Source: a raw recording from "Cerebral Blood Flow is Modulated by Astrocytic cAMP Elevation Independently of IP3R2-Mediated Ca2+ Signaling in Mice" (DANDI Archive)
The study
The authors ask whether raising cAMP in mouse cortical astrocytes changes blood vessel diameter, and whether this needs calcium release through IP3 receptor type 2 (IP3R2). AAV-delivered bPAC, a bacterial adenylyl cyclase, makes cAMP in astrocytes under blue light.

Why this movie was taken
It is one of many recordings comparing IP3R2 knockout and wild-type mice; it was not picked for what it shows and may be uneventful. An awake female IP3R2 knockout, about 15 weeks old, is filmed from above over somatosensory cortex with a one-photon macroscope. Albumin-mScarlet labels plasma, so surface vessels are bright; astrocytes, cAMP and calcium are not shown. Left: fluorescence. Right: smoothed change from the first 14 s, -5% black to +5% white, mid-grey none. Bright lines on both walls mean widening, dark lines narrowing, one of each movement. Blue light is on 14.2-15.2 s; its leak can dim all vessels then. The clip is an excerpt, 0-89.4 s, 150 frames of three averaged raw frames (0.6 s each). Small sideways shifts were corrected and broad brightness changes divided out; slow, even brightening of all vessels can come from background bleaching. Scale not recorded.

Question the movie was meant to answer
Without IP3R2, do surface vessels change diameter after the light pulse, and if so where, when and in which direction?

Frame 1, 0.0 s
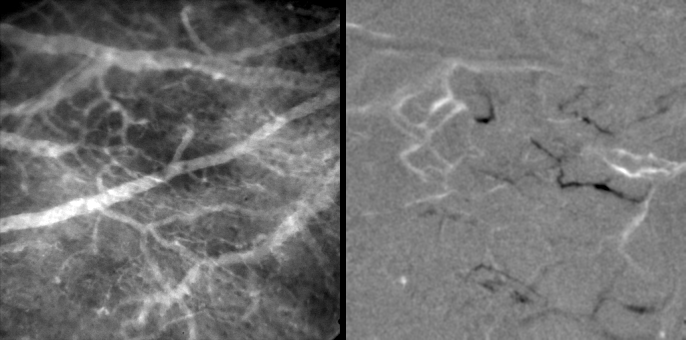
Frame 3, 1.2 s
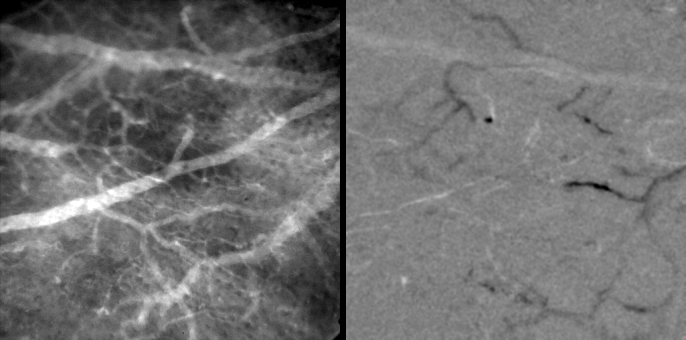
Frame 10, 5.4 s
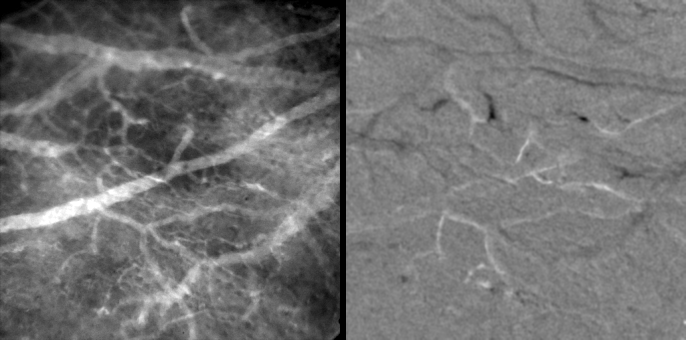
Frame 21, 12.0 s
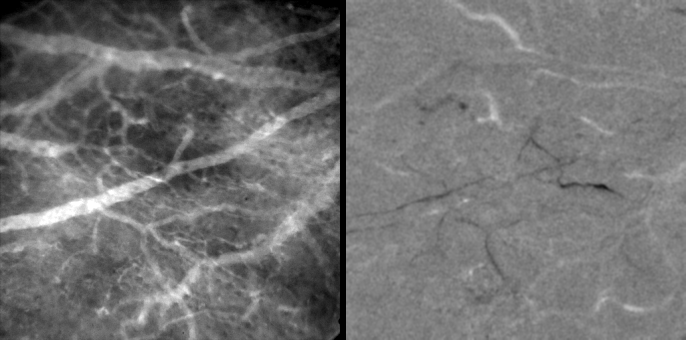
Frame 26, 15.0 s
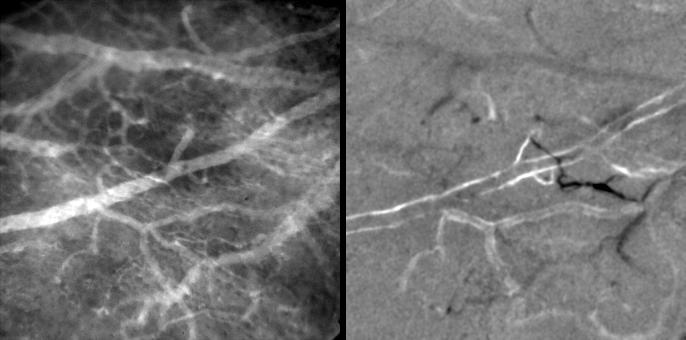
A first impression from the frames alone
Two neighbouring venules seem to swap red cells and plasma in opposition, then lock into one state. Seen: at 0.0 s the mid-field vessel is dark while the neighbour is bright. At 5.4-10.2 s the mid-field vessel is bright and the neighbour is no longer bright, perhaps darker. From 15.0 s the first pattern returns, and it remains recognisable, though weaker in the neighbour, to 89.4 s. The notes follow only the dark vessel. Established: where small vessels divide, red cells split unequally, and network models can have more than one stable haematocrit distribution. Inference: a shared upstream branch may send red cells preferentially to one path and switch between two states. The mid-field vessel refills with dark blood by 12.0 s, before the light, so light did not start its switch. Caveat: the map is relative to the first 14 s, so a state that was brief in that window looks permanent later.

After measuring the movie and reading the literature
Two bridged brain vessels swap red cells, plasma
In one awake mouse, two small neighbouring vessels over the brain, apparently joined by a thin side branch, switched twice in opposite directions between darker, probably red-cell-rich blood and brighter, plasma-rich blood within 14 seconds, then kept one arrangement for the remaining 75 seconds of the clip.

What cannot be tested comes first: these files hold no red-cell label, no flow speed, no view of the feeding branch and no second trial of this field. The claim is about one pair of vessels in one animal.

Labelled plasma makes vessels bright, so a darker vessel probably holds more red cells. The mid-field vessel goes dark, bright, dark while its neighbour goes bright, dim, bright; both switches are opposite in sign. A bright front runs down the mid-field vessel in about two seconds and dark blood later refills it. Image shift was under 0.2 px. The second switch began 3.4 s before the light.

Processing could affect some of this, but not the swap. The left panel agrees without baseline subtraction, yet both panels had broad brightness divided out, so they are not fully independent. Averaging three raw frames limits timing to 0.6 s and blurs the order of events. Taking an excerpt cuts the first switch and makes the last state look permanent: "lock" means only "until the clip ended".

The opposition rests on those two switches. Afterwards the small fluctuations are unrelated (partial r 0.01). The pair is not alone, either: 33 and 28 regions changed at the two switches and three small distant regions repeated one of the patterns, though the neighbour is far the largest. A disturbance of the whole field therefore remains a serious rival.

In favour of a link, fluctuations in the dark vessel reappear one frame later along a thin spur toward the neighbour (r 0.58 and 0.52; 0.50 and 0.40 without the two largest packets; 4 of 5 packets), but not in the neighbour's upstream part (-0.01). Past the apparent join the signal is weak (0.21), so the connection is probable, not proven. It also shows that the dark vessel was flowing.

The best reading is redistribution of red cells between bridged vessels after an upstream change. The nearest opened work, PMC9270315, predicts several steady states for two branches joined by a redundant vessel; PMC11757897 leaves switching between states to future work. What is left as new is one apparent living example. The mid-field vessel's upstream limb also switches, and the spur dimmed at 5.4 s when that vessel brightened, so the models' mechanism is not shown.

No like pair appeared in 0 of 5 other movies, but the detector often misses the weaker partner. The source paper could not be obtained; its record does not mention this.

Decisive next: the full 1600 frames and other trials, then red-cell line scans in both vessels, spur and feed. Repeated opposed switches under a steady feed would favour bistability; feed changes before each switch would reject it.

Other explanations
1. Unrelated changes in separately fed vessels, or a field-wide disturbance shifting many vessels, each in its own direction: about 27%. For: 33 and 28 regions changed at the two switches, three small distant regions repeated one of the patterns, and such patterns are common later; no residual relation once settled. Against: V2 is much the largest region with its pattern, timing matched within about a frame at each onset, and the spur points to a physical link.
2. Transient obstruction, such as a white cell, diverting cells: about 9%; it could also be the upstream cause. For: abrupt steps. Against: no plug seen; V1 in its dark state passed packets at 31.8 and 75.6 s.
3. Diameter change or pressure from the dilating artery: about 3%. Against: the switches precede the artery's wall peaks at 6 and 15-16 s, and later dilations at 24.6, 51 and 78.6 s caused no switch. Diameter of V1 and V2 themselves was not measured.
4. Drift, focus, bleaching or processing: about 1%. Against: travelling fronts and shifts under 0.2 px.

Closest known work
Nearest, PMC9270315 (opened by passages): model of two branches joined by a redundant vessel, giving multiple steady states and oscillations; it cites oscillations seen in vivo and in vitro. Same: bridged pair, unequal red-cell distribution. Left as new: one apparent living example in awake mouse, with two opposed switches and long persistence; not a demonstration of the model's mechanism.
PMC11757897 (opened by passages): links multiple equilibria to redundant vessels and names stochastic switching between them as future work. Theory only.
PMC12340613 (opened by passages): capillary stalls with falling red-cell flux in awake mouse cortex. Different: single capillaries, flow lost; V1 here still flows.
PMC10487464 (opened by passages): related study with the same plasma label through thinned skull; follows arteriole diameter. Nothing on partitioning in the passages read.
PMC7571285 (not opened, abstract): artificial networks in which dilating a channel redistributes red cells; imposed, in vitro.

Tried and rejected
- Continuous exchange: rejected.
- V1 stalled in its dark state: rejected; packets cross it.
- Movement or focus: rejected.
- Light as trigger: rejected; the second switch began at 10.8 s. A role of light in keeping the later state is untestable here.
- The spur as halo or blur of V1: rejected; the flank is negative while the spur is positive one frame later.
- V2 dipping when V1 passes a packet: unclear; V2 upstream was -0.25 at frame 54 and -0.48 at frame 127, SD 0.21, but no relation over all late frames.
- Shared upstream junction near (235,150): not settled; noisy beside the artery.
- Travelling front in V2: not resolved at 0.6 s.

